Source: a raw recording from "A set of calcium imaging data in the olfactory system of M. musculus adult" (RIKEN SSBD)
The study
Two-photon GCaMP imaging in living adult mice of sensory neurons, their axon terminals in olfactory bulb glomeruli, and mitral/tufted (M/T) cells. The collection was made to compare activity during nasal airflow (natural breathing, artificial sniffing or continuous flow) and during odors at several dilutions.

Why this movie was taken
It is one trial of a concentration series that also includes blank, benzaldehyde-mixture and other valeraldehyde-mixture trials. The mouse is tracheotomized, with artificial sniffing at one cycle per 0.6 s (inferred). GCaMP3 is in M/T cells (dendrites in glomeruli, inferred). Odor: mixture containing valeraldehyde, 1:900 (inferred from the file label; proportions unknown). Stimulus times are not recorded; onset near 55 s is inferred from sampled trials of the series, and the end is unknown. Both panels show the same 509 x 24 µm strip. Top: fluorescence (gray, lightly smoothed). Bottom: dF/F against the mean of 48-53 s, blurred by 4 µm: black no change, red +30%, yellow +80%, white +150% or more, blue -25%, cyan -50%. There are 207 frames, 0.106 s apart, each the mean of 3 scans, from 48.0 to 69.8 s of a 73 s recording. Detector offset, motion and bleaching are not corrected, so shifts or drift can mimic signal changes.

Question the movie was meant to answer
Does M/T-cell calcium signal along this strip change around the inferred odor time, and if so where, in which direction and for how long?

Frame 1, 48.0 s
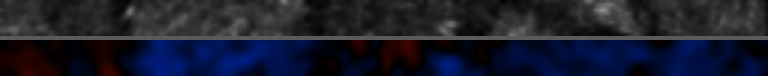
The mitral and tufted (M/T) cells carry the olfactory bulb's output, and their GCaMP3 reports calcium in what are probably apical dendritic tufts inside glomeruli. In the mouse, each glomerulus gathers sensory axons expressing one odorant receptor. Their glutamate depolarizes the tufts and calcium enters, while periglomerular and granule cells supply inhibition that can push activity below rest. The strip is long enough to cross several glomeruli; its brighter, mottled stretches separated by dim gaps fit tufts divided by periglomerular tissue, although borders cannot be assigned from one frame.

Sensory neurons also respond to the airflow itself, so artificial sniffing can drive M/T cells rhythmically without odor. The experiment asks what a valeraldehyde-containing mixture adds to that drive, and which glomeruli it excites or suppresses.

The cells are now in their pre-odor state, about 7 s before the inferred onset. Calcium signal in several tuft-like stretches lies modestly below the baseline average, while a few smaller patches lie slightly above it, and none shows a strong rise. The widespread dip could be the low phase of a sniff-locked rhythm, a slower spontaneous fluctuation, or slight tissue movement; one frame cannot separate these, and it is not evidence of odor inhibition.

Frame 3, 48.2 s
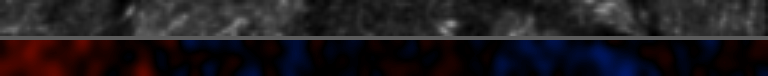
The M/T tufts leave their low-calcium state at different times, well before the inferred odor. The longest bright tuft-like stretch, below baseline at first, is still mostly low after 0.1 s and near baseline by 0.2 s. The dimmer tissue at the far end of the strip beyond the brightest tuft recovers within the first 0.1 s, while that brightest tuft and its neighbor stay low. At the opposite end, calcium signal starts slightly above baseline and climbs modestly.

A recovery this quick fits within a third of a 0.6 s sniff cycle, so airflow-driven sensory input, depolarizing tufts at different phases in different glomeruli, is a plausible cause. Such phase differences are known from other M/T-cell recordings. The regional staggering argues against one uniform brightness change, but the swings are small and the fine bright processes alter slightly, so local tissue movement could contribute. Only repetition at the sniff period would establish a rhythm.

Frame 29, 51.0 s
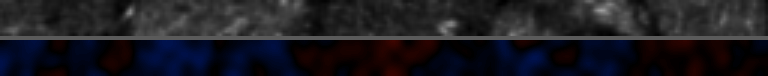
The M/T tufts keep cycling around baseline with no odor, once per 0.6 s, and neighboring regions often move in opposite directions. The brightest tuft and its neighbor peak about 10% above baseline near 48.4, 49.0, 49.6, 50.2 and 50.8 s and fall about as far below it in between. The far-end tissue beyond them does nearly the reverse by roughly 5%, dipping around those peaks. The long tuft-like stretch swings by only about 5% and peaks slightly earlier than the brightest tuft, so it is already falling below baseline by 51.0 s.

Five swings at the artificial sniff's period make sniff drive the likeliest cause: airflow probably excites glomeruli at different phases, with local inhibition perhaps shaping the troughs. The tissue shifts sideways by well under 1 µm, so lateral movement is not the source, though airflow-locked movement in depth could still add to it. A later odor effect must outlast or exceed these swings.

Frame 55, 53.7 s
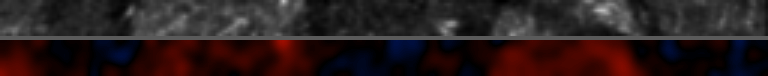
The M/T tufts are still cycling without odor, one swing per sniff, and the phase pattern repeats. The brightest tuft and its neighbor rise together near 51.4, 51.9, 52.6, 53.2 and 53.7 s, each time about 10% above baseline, and drop about as far below it in between, at 52.3 and again at 53.5 s. Each artificial sniff probably renews airflow-driven sensory input; under artificial sniffing, such responses are known in both sensory axons and mitral-cell dendrites [PMC13116878]. The long tuft-like stretch leads the pair by roughly 0.05 s, perhaps through different receptor input or local inhibition. The far-end tissue peaks at 52.3 s, in the brightest tuft's trough.

In the blank trial of this series the long stretch and far end cycle at least as strongly, but this pair barely does. Airflow alone may therefore not set the pair's drive; trace odor, brain state or a slightly different focal plane could matter. The rise at 53.7 s is no larger than that at 51.4 s, so it is not an early odor response.

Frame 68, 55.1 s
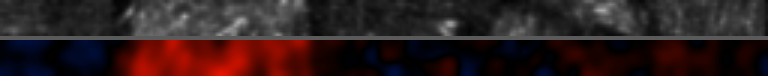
The M/T tufts keep cycling, and the long tuft-like stretch may now be starting its odor response. The brightest tuft and its neighbor are raised near 53.7, 54.3 and 54.9 s and low at 54.1 and 54.7 s, while the far-end tissue is raised in both troughs. Two more full swings at 0.6 s spacing again support sniff-locked drive.

At 55.1 s the long stretch breaks from the pattern. Its calcium signal climbs to about 15-20% above baseline across nearly its whole width, whereas two sniffs earlier at the same phase (53.9 s) it sat near baseline. This is at least twice the stretch's own highest pre-odor level. The rise ends at the stretch's own borders, and the brightest tuft stays near baseline. Odor-activated receptor input to one glomerulus would probably look like this. Still, it is one frame, so persistence must decide.

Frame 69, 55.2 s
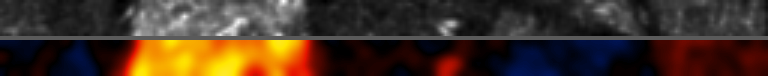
The long tuft-like stretch is now in a strong excitatory response, probably to odor. Its M/T dendrites go from about 30% above baseline to roughly 60-80% over most of the stretch within 0.1 s. This exceeds any pre-odor swing noted here and removes most of my doubt about 55.1 s. The stretch's fine processes brighten in place while the tissue just outside its borders stays near baseline, so movement is an unlikely cause.

Such a steep, nearly simultaneous rise suggests that many sensory axons of one receptor type are releasing glutamate together onto a shared glomerulus. In other work, external tufted cells and dendritic coupling help recruit the whole tuft, and could do so here.

The brightest tuft and its neighbor dip modestly while the far-end tissue rises, as expected at this sniff phase (compare 54.1 and 54.7 s). That dip is therefore not yet evidence of odor-driven lateral inhibition. How long the excitation lasts remains open.

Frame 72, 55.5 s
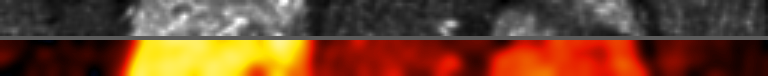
The long tuft-like stretch finishes its fast rise and reaches a plateau, while the brightest tuft and its neighbor follow on their usual sniff phase. Calcium signal in the long stretch climbs to roughly 95-105% above baseline by 55.3-55.4 s and eases only slightly by 55.5 s. Receptor input probably surged and then leveled off, but GCaMP3's slow decay could also hold the signal up after input falls. One small patch inside the stretch stays much weaker, so not every element there responds equally.

The brightest tuft and its neighbor go from a slight dip to about 20% at 55.4 s and 35% at 55.5 s, just when the peaks at 54.3 and 54.9 s predict the next one. This peak is about three times the pre-odor ones, so odor is probably amplifying a sniff-timed input to them. The far-end tissue stays near 5-10% and shows no comparable rise. A small bright structure between the long stretch and this pair peaks near 55.4 s, then declines; it may be a single cell or process.

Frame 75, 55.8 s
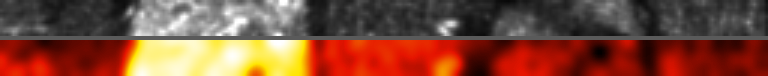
The long tuft-like stretch takes a second step up, so the earlier plateau was probably a pause between sniffs. Its M/T calcium holds at about 80-100% above baseline through 55.6 s, starts up at 55.7 s and passes 100% across most of its width by 55.8 s. This climb comes about 0.6 s after the first, as expected if each artificial sniff delivers another burst of receptor input before GCaMP3 signal has decayed. The weak patch inside it still lags.

The tuft that was brightest at rest and its neighbor fall from about 35% to 15-25%, again opposite to the far-end tissue, which rises. However, their signal stays above baseline at a phase where it dipped at 55.2 s, so odor may be adding a slower excitation. Tissue between the glomeruli also climbs to about 30%, through broader dendritic activity or out-of-focus light. The small bright structure reaches about 50%, so its earlier decline was only temporary.

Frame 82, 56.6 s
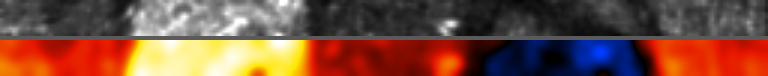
The brightest-at-rest tuft and its neighbor switch from excitation to the start of suppression, so their earlier raised signal (55.8 s) was not the start of lasting odor excitation. Their M/T calcium keeps falling at 56.0 s, when their usual rhythm predicts a rise, drops below baseline by 56.3 s and reaches about -15% in the brightest tuft and -5 to -10% in its neighbor by 56.4-56.5 s, with slight, patchy recovery at 56.6 s. Tissue on both sides stays elevated and the fine processes hold their places, which argues against movement or global dimming. Probably, local inhibitory neurons recruited by active glomeruli are overriding this pair's airflow-driven input; reduced sensory input could look the same. In other M/T recordings, stronger excitation goes with stronger suppression in subsets of glomeruli [PMC11908152].

The long tuft-like stretch remains strongly excited, easing to about 80% above baseline at 56.3 s before passing 100% again by 56.5 s. This third rise supports renewed receptor input with each sniff. The tissue at both ends of the strip also climbs, to roughly 35%, so excitation and suppression now coexist in neighboring territories.

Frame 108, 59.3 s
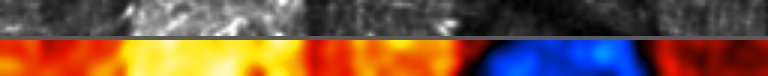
The brightest-at-rest tuft and its neighbor are now under deepening suppression that starts gently and builds over several sniffs. Until 57.9 s their M/T calcium still swings with each sniff: the neighbor returns to baseline near 56.8 and 57.4 s and falls to about -10% between, while the brightest tuft swings from near baseline to about -19%. From 58.0 s the returns fail, and by 58.9-59.3 s the brightest tuft sits at about -25% and the neighbor at -20%, with little sniff swing left. Frames three sniffs apart (57.5 and 59.3 s) share a phase, so the deepening is more than sniff rhythm. Continuing recruitment of local inhibition is probable, but withdrawal of sensory drive is not excluded. Such a fall implies substantial ongoing activity at rest.

The long stretch stays strongly excited, swinging between about 85-95% and 120-125% with every sniff, as renewed sensory input would produce. Its peaks now come about 0.2 s earlier in the sniff than before odor, perhaps because receptors reach threshold sooner. The adjoining end is recruited too, swinging between roughly 35% and 60%.

The tissue between the glomeruli reaches 40-50% at 57.5 and 59.3 s, when the long stretch is near its trough, and leads its peaks by 0.15-0.2 s. This timing weakens my earlier suggestion of out-of-focus light and favors activity in its own dendrites.

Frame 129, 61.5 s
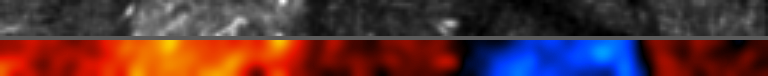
The odor excitation is now collapsing, probably because receptor input has stopped or weakened. The long stretch keeps cycling through 60.8 s, above 100% at 59.6, 60.1 and 60.8 s and about 85-90% at 59.3 and 60.5 s, while the tissue between the glomeruli peaks 0.15-0.2 s ahead of it. Cycles one after another match closely, so the drive was still being renewed.

That pattern then breaks. At 61.1 s both territories are weaker than at the same phase in 60.5 s; the sniff peak due at about 61.3 s reaches only about 85% instead of 120%, and by 61.5 s, when the long stretch should still be near 95%, it has fallen to roughly 45-50%, with the intervening tissue near 15%. A weak or missing sniff burst followed by GCaMP3 decay would look like this. Both ends of the strip decline too.

The suppressed pair deepens slightly to its lowest level near 60.7 s, about -25% in the neighbor and -33% in the brightest tuft, and is still at about -23 to -28% at 61.5 s, so inhibition has not lifted with the excitation. Slow interneuron activity could sustain it, as could adapted sensory drive. Its steadiness argues against global dimming. One sniff is too short to exclude a temporary dip.

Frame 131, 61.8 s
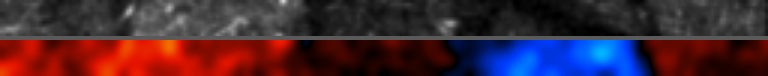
The M/T cells continue to lose their odor excitation, with no new sniff-driven rise to rescue it. The long stretch falls steadily from roughly 45% to just over 20% above baseline in under 0.3 s, and its warmest spots fade in place. The tissue between the glomeruli drops to near baseline at 61.7-61.8 s, just when its own sniff phase predicts a high (compare 60.5 s). Both territories have now missed an expected rise, which makes a chance dip less likely and a loss of odor-driven receptor input more likely. The smooth fall probably combines calcium clearance with GCaMP3's slow decay, so firing may have dropped earlier than the signal shows.

The suppressed pair stays at about -25 to -30%, and tissue on its border toward the small bright structure slips slightly below baseline, perhaps because fading excitation had masked weak inhibition there. Suppression is therefore outlasting most of the excitation. Persistent interneuron activity or reduced airflow-driven input could each explain this.

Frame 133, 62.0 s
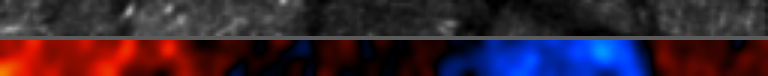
The M/T excitation is now running out across the long tuft-like stretch. The half beside the intervening tissue falls from just under 20% above baseline to near zero in roughly 0.2 s, while the other half falls in step from under 30% to about 15% and the adjoining end of the strip still holds about 25%. The fine processes keep their places, so local calcium loss is likelier than movement. The stretch was high at this sniff phase during odor (59.6 and 60.8 s), so another expected burst is missing, which strengthens the case for lost odor drive.

The two halves already differed by about 10 percentage points during the odor and now decline in parallel, so the visible split probably reflects a weaker response in one half reaching baseline first. It gives no good reason to divide the stretch into two glomeruli.

The suppressed pair stays mostly 20-30% below baseline, with its weak edge now reaching the small bright structure. Inhibition, or reduced airflow drive, has still not lifted.

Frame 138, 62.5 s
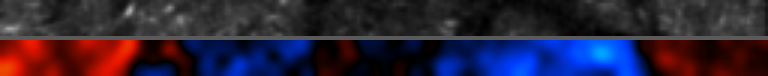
The long tuft-like stretch has now lost its odor excitation and slipped below its resting level. The half beside the intervening tissue crosses first, reaching about -5 to -10% by 62.3-62.5 s. The other half, which responded more strongly, is still near zero, leaving only one fading warm spot and weak residual signal. The signal is below baseline at 62.5 s, a sniff phase that was high during odor (60.1 s), consistent with sustained loss of odor drive. The undershoot could reflect lingering inhibition, adapted receptor neurons or afterhyperpolarization, though a pre-odor-sized trough is not excluded.

The adjoining end of the strip dips around 62.2 s, then recovers to roughly 20%, stopping sharply at the stretch's border. It is probably separate tissue with its own, longer-lasting input. The suppressed pair stays about 20-30% below baseline, with no lasting release. Because both ends remain above baseline, weakly at the far end, global dimming alone cannot explain these drops.

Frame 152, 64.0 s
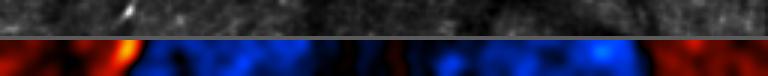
The long tuft-like stretch now stays below rest through about two and a half sniffs, so its undershoot is not simply a sniff trough. Its M/T calcium swings only slightly, between about -3 and -10%, then settles near -13% by 64.0 s as its last warm spot fades. Lingering inhibition or adapted receptor input could hold it down. One branched fine process brightens there at 63.0-63.2 s, then fades by 63.5 s, perhaps a brief dendritic calcium transient, though slight focal movement could mimic it.

Airflow-driven input probably persists: both ends of the strip stay above baseline and swing together, higher near 62.5 (weakly at the far end), 63.0-63.2 and 63.8 s and lower at 62.7, 63.5 and 64.0 s, which fits 0.6 s sniffs.

A bright elongated process on the border between the long stretch and the adjoining end instead climbs from about 35-45% to 65% in its core, a local late activation of unknown cause. The suppressed pair resumes visible sniff swings while its average rises, from about -24% at 62 s to -17% at 64 s, so recovery has begun slowly.

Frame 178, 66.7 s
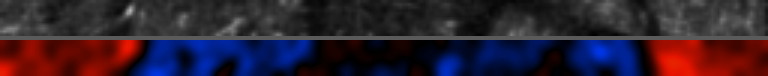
The suppressed pair continues to recover, while airflow-driven cycling shows through again. Its M/T calcium is about -15 to -20% at 64.0 s but only about -5 to -10% at 65.8 s, three sniffs later at the same phase. It dips again at 65.4 s, to about -15 to -20%, and nears baseline in many places at 66.3 s, so recovery is partial and uneven, probably as inhibition weakens or sensory drive returns. Both ends of the strip also swing with each sniff; they weaken at 66.3 s and rebound to roughly 15-20% at 66.7 s, shortly after the pair's dip.

The long stretch stays near -10 to -15%, so its undershoot lasts several seconds. Its branched process is clearer at 64.9 and 66.7 s than at 64.0 and 65.8 s, so my earlier isolated-transient reading now looks less likely than sniff-locked input or focal movement. The border process fades from about 65% to 30%, so its late activation was temporary.

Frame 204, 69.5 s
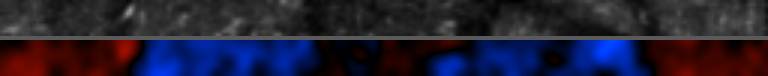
The M/T cells have gone back to sniff-locked cycling, but around levels that odor appears to have shifted. The suppressed pair is near baseline at 68.1 s, with a few spots above it, as at 66.3 s. This phase was close to its pre-odor peaks but sat at about -25% at 61.5 s, so inhibition has probably eased or sensory drive returned. Recovery is incomplete: the peaks fall short of their pre-odor height, and the pair is still about 10-20% below baseline at 67.2, 67.7 and 69.1 s. My 66.3 s reading therefore partly caught a sniff peak.

Both ends swing once per sniff as well, peaking roughly 0.15 s before the pair, and mostly stay 5-18% above baseline. For the far end this is about a quarter cycle, where before odor its phase was nearly opposite. The far end's highs shrink from nearly 20% to about 12%, so its extra excitation or a slow drift may be fading.

The long stretch remains near -10 to -15%, easing to about -5% at 69.1 s. Its branched process brightens then as the border process dims, which makes focal movement more plausible there.

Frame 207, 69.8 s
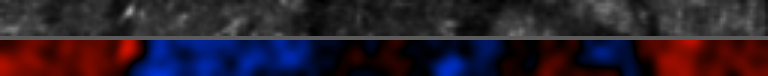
The suppressed pair gets another sniff-timed calcium rise, so its drive, or its release from inhibition, still recurs every 0.6 s. The brightest-at-rest tuft and its neighbor remain about 12-18% below baseline at 69.6 s, ease by 69.7 s and come near baseline at 69.8 s, slightly above it in patches. That is three sniffs after 68.1 s, and about 0.1 s earlier in the sniff than its pre-odor peaks, so odor may have left its timing as well as its level changed. The small bright structure beside them stays below baseline, so recovery remains local.

The far end holds about 10-13%, no higher than its last few peaks, and overlaps the pair's rise instead of opposing it. Airflow-locked movement in depth could contribute.

The long stretch stays near -10%, over 7 s after its excitation collapsed. The movie therefore ends with strong odor excitation over, while longer aftereffects, probably lingering inhibition or receptor adaptation, persist unevenly. Uncorrected drift could add to these offsets, but their opposite signs argue against drift alone.

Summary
M/T cells receive receptor-specific input in glomeruli, and local interneurons shape their output. Their GCaMP3 signal reports dendritic calcium, not spikes. Before odor (48-55 s), every 0.6 s sniff moved the brightest-at-rest tuft and its neighbor by about 10% either way, nearly opposite to the far-end tissue, so airflow probably drives them at different phases. From 55.1 s a long tuft-like stretch rose steeply, passing 100% above baseline and then swinging between about 85% and 125% with each sniff until 60.8 s, probably as each sniff renewed receptor input. The adjoining end (to about 65%), intervening tissue (to about 50%) and far end (to about 35%) joined more weakly. The pair was briefly excited to about 35% at 55.5 s, then fell below baseline by 56.3 s and sank gradually to about -25 to -33% near 60.7 s, probably through interneuron inhibition, although lost sensory drive would look similar. Excitation collapsed at 61.1-62.5 s, and the long stretch then stayed about 10-15% below baseline to the end. The pair recovered slowly from about 62-63 s, its sniff peaks nearing baseline by 66.3, 68.1 and 69.8 s.

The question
Yes: M/T calcium changes in both directions at the inferred odor time. The long stretch is excited from 55.1 s for about 6-7 s (55.1, 59.3 s), then falls below baseline (62.5, 69.8 s). The intervening tissue is excited from about 55.3 to 61.7 s, while both ends stay mostly raised to the end. The neighboring pair shows a brief excitation (55.5 s), then suppression from about 56.3 s with partial recovery (59.3, 69.8 s). The series' blank trial shows none of the strong changes, only sniff cycling, a rise of about 10% in the intervening tissue from 55.8 to 60.7 s, and slow drift of a few percent. A small part of the intervening response may therefore come from stimulus delivery or trace odor. The long stretch also responds to valeraldehyde mixtures at 1:2700 and 1:8100 and to a benzaldehyde mixture, so its excitation is odor-driven but not specific to valeraldehyde. Stimulus times remain inferred.

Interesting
1. Suppression of the pair lags excitation of the long stretch by about 1.2 s, follows a brief excitation, builds over several sniffs and outlasts the excitation. Slow interneuron recruitment could explain this, as could lost or adapted receptor input. In other M/T recordings, stronger excitation goes with stronger suppression in subsets of glomeruli [PMC11908152]. I am confident of the timing, not the cause. Imaging receptor axon terminals in the same glomeruli, then locally blocking GABA receptors, would separate these.

2. The long stretch stays below rest for over 7 s after its excitation collapses. This could be receptor adaptation, lingering inhibition or afterhyperpolarization. The other three odor trials examined show the same undershoot, and the blank drifts only about 1-2% at 64-66 s, so I am fairly confident it is real; by the end the blank has drifted to about -7%, so its final size is less sure. Terminal imaging and a test odor pulse during the undershoot would show whether sensitivity is reduced.

3. Odor shifts sniff timing. The long stretch peaks about 0.2 s earlier in the sniff during odor than before it, in all four odor trials examined, and the intervening tissue peaks about 0.15 s ahead of it, so it is high when the long stretch is near its trough (57.5, 59.3, 60.5 s). Earlier receptor activation or altered inhibition could set these phases. Confidence in the timing is good, because sideways movement at the sniff rhythm is well under 1 µm, but movement in depth is not excluded. The pair's pre-odor cycling is nearly absent in the blank, so airflow may not be its only drive. Changing the sniff rate and adding a calcium-insensitive marker would test this.

